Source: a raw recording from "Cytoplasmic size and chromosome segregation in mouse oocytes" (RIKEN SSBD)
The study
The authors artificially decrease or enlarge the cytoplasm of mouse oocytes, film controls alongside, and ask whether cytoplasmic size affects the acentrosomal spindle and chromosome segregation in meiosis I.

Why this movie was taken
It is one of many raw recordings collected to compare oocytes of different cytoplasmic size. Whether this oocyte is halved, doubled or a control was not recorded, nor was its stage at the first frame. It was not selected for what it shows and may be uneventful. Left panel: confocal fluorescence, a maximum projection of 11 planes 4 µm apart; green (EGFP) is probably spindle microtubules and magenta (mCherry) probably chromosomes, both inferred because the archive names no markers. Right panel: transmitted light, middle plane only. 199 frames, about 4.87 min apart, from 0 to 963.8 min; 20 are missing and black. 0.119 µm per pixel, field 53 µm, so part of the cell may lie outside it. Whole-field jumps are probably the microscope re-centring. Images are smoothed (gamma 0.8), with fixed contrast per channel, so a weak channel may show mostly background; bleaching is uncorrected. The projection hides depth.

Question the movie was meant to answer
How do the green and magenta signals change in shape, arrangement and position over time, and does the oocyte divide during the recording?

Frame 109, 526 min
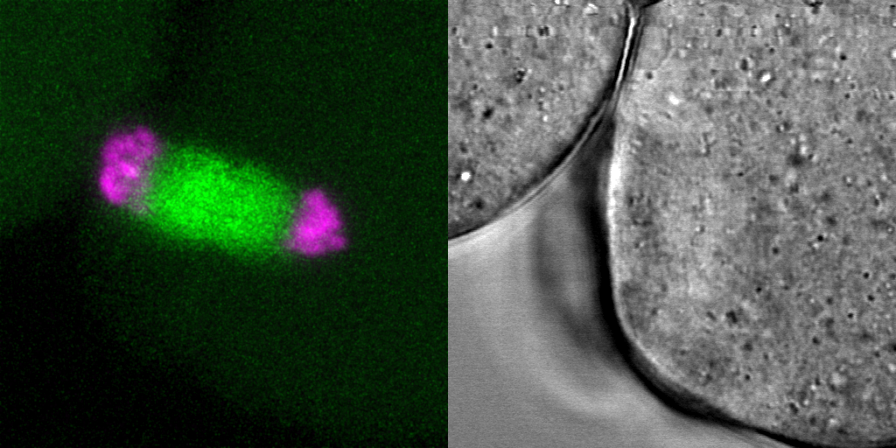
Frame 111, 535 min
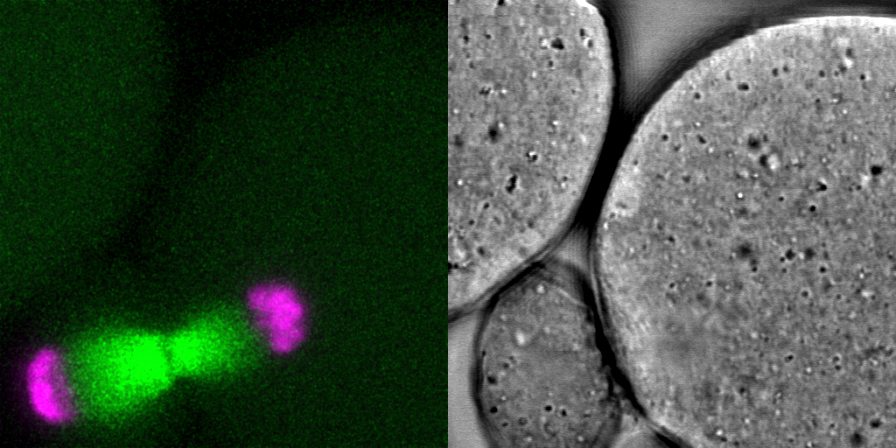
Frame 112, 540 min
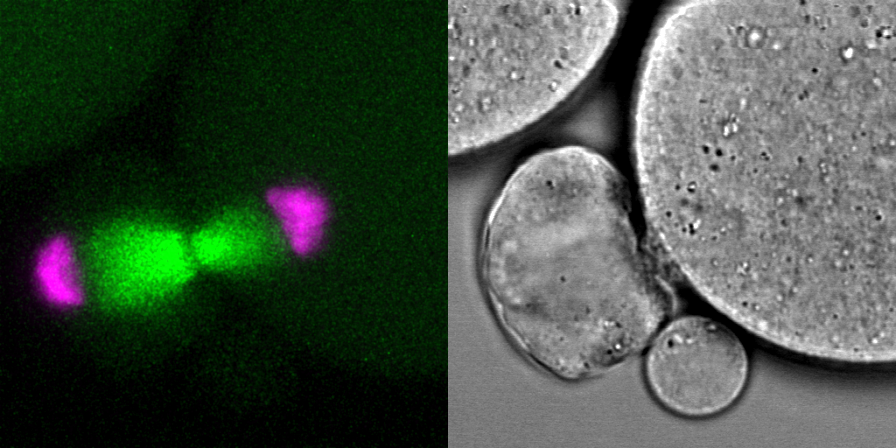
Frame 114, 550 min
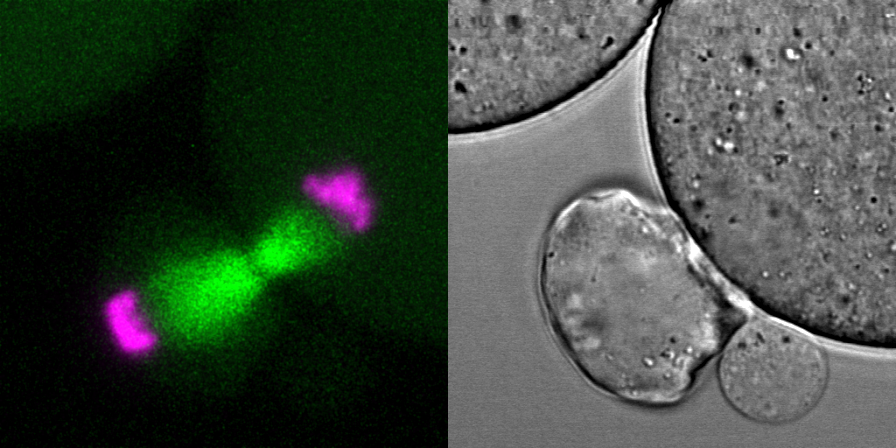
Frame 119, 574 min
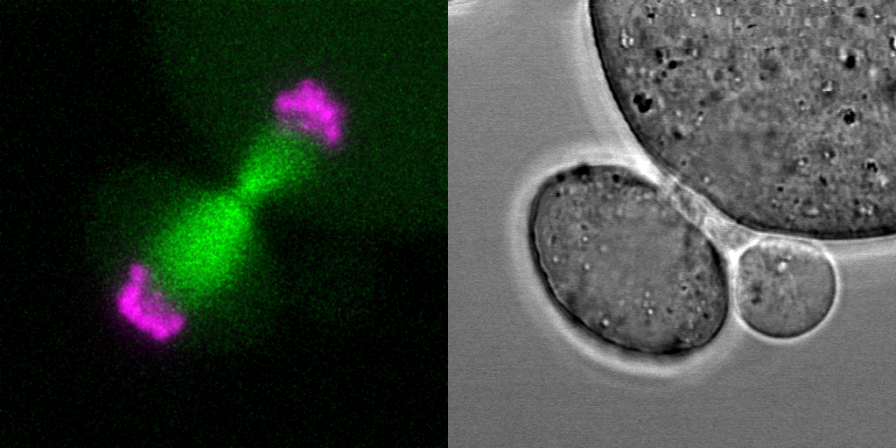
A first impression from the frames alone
The midzone seam shifts toward the oocyte chromosomes, leaving a longer and wider half-spindle in the polar body. Frames: read roughly from the contact sheets, the seam is near the middle at 521 min (about 12 µm from the outer set, 13 µm from the inner). The polar body half and oocyte half then measure about 15 and 13 µm at 535 min, 16 and 12 µm at 540-550 min (nearer 17 and 12 at 550), and 18 and 12 µm at 574 min. The distance between sets stays near 29 µm, and the polar body half is also wider and holds more EGFP. Tilt of a straight spindle would shorten both halves equally, so the changing ratio is harder to explain by viewing angle. The notes treat this period as a static telophase spindle. Inference: the oocyte half may shorten while the polar body half grows or slides through the ring, or the furrow may be pulled toward the oocyte. Either would give the polar body an unequal share of microtubules and perhaps a head start on its next spindle.

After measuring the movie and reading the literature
Polar body ends up with the larger half-spindle
In three of three measurable mouse oocytes, the spindle joining egg and first polar body starts symmetric, but by late division the projected part inside the tiny polar body is longer and has about twice the total green signal of the part left in the egg; why is not known.

True 3D lengths, summed intensities and polymer marking cannot be obtained from these projected movies, so what follows is projected geometry and its cause is untested.

A mouse oocyte divides very unequally, yet its spindle begins anaphase symmetric. Here the seam lies halfway between the chromosome sets at 516-521 min (fraction 0.49-0.50). Over the next 20 min, as the furrow closes and the polar body rounds up, the halves diverge: 16.3 µm in the polar body against 13.4 in the oocyte at 540 min, 18.6 against 14.0 at 584. Mid-half width is 8.4 against 5.1 µm at 540 min, and the green ratio rises from about 1 to 2 and later 2.3-2.5.

The first reader's observation holds, with corrections: in this oocyte the oocyte half does not shorten, and most of the shift comes at 526-540 min.

Three of three measurable oocytes show it, with no overlap between early and late seam fractions (0.48-0.52, then 0.53-0.58). Median green ratios go from 1.05-1.16 to 1.92-2.02. The fourth movie divides abnormally and is not counted, though 5 of its 6 measured frames agree in sign.

Could projection have produced it? Not easily in L22, where an edge-on chromosome plate limits tilt, or in L45, where foreshortening leaves the waist-based fraction unchanged. In the main movie alone a strongly bent spindle is not excluded. A maximum projection also does not measure polymer volume. Dimming on the oocyte side is controlled with the chromosome channel: corrected ratios still reach 1.98 and 2.01 in main and L45, but only 1.44 in L22, with overlapping ranges. Clipping works against the effect.

Evidence against a simple story: L45's independent on-axis seam shows no shift in three late frames; its green ratio drops back to 1.6-1.9; near the chromosomes L22's oocyte half is as wide or wider; and the half that changes differs between oocytes. L22 loses oocyte-side green while the polar body side is steady, whereas main and L45 first gain on the polar body side. Growth, loss, sliding and furrow mechanics therefore remain open, as does any head start for the polar body spindle.

The nearest paper opened describes an egg-side ball in a polar-body socket at telophase I, lost in symmetric division, and more EB3 on the egg side. The curved seam in L22 fits that shape. Unequal half lengths and total signal were not in the passages read; another paper puts furrowing midway along the spindle. The source paper's full text was not found. This is a reproducible, modest extension of a known kind of asymmetry.

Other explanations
1. Viewing angle, bent spindle or other projection effect (0.10).
For: maximum projection hides depth; in-plane bends reach 17 degrees (main) and 25 degrees (L45, one frame); in main about 39 degrees of extra tilt of the oocyte half would suffice, and its plate thickness does not exclude that.
Against: bend is 0-5 degrees at 560-584 min in main with the ratio unchanged; in L45 the span shrinks from 29.0 to 20.6 µm with the waist-based fraction still 0.55-0.58; in L22 the oocyte plate is edge-on (2.7-3.1 µm thick, 8-10 µm wide), limiting tilt to about 18-22 degrees if the plate is perpendicular to its half, which could raise 12.9 µm only to about 13.9, below 15.7. All 3 oocytes err in the same direction.

2. Optical attenuation or focus on the oocyte side (0.05 for the whole effect; part of the green ratio in L22 is likely).
For: L22 red ratio 1.2-1.4; mean green brightness is already higher on the PB side at the start (99/86 main, 123/90 L22).
Against: red-corrected green still doubles in main and L45; lengths, widths and areas do not depend much on brightness.

3. Clipping or bleaching (below 0.03). Clipping affects the PB half more, so it understates the ratio; bleaching is shared.

4. Furrow pulled toward the oocyte chromosomes, or oocyte half shortening (0.25 as a contributor). Against in main; small shortening in L22; L45 cannot decide.

5. Microtubules sliding through the ring into the PB: untested. L22 loses oocyte-side green without PB gain, against transfer there; main and L45 do not exclude it.

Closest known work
Nearest: PMC10654508 (oocyte meiotic midbody cap, 2023; opened). Same: mouse telophase I microtubules are asymmetric across the midzone, with an egg-side ball in a polar-body socket, lost when division is forced to be symmetric. Different: the passages read describe the shape at the dark zone, not half-spindle length, width or total signal, and EB3-GFP is reported MORE abundant on the egg side, opposite in sign to total EGFP here (EB3 marks growing plus ends; a different quantity). Left as new: the measured change from equal to unequal halves and its timing.

PMC13689505 (review; opened at passages): repeats the ball-socket asymmetry and asymmetric arms; no half lengths there.

PMC6168559 (opened): spindle length, midzone width and migration after anaphase onset; says furrowing is midway along the spindle, which fits the symmetric start here; the halves are not split later in the passages read.

PMC7341875 (opened at passages): midzone movement, not half-spindles. PMC3179692 (opened at passages): midzone and furrows in second polar body extrusion. PMC10979585 (opened at passages): telophase midbody. No unequal halves found in these.

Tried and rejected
- Edge-of-chromosome distances: failed at frame 111, replaced by centroids.
- "Oocyte half held at 13 µm" as a general rule: dropped, it holds in 1 of 3 (main).
- Attenuation, using the red channel: rejected as the whole cause; contributes in L22.
- Tilt: rejected as the whole cause in L22 and L45; not strictly excluded in main.
- On-axis dip as sole seam definition: in late L45 a bright spot lies at the waist, so dip and waist disagree.
- L1: measured in a check but not counted (abnormal; 1 of 6 frames failed).
- A last search on pre-anaphase spindle asymmetry was refused (limit reached).

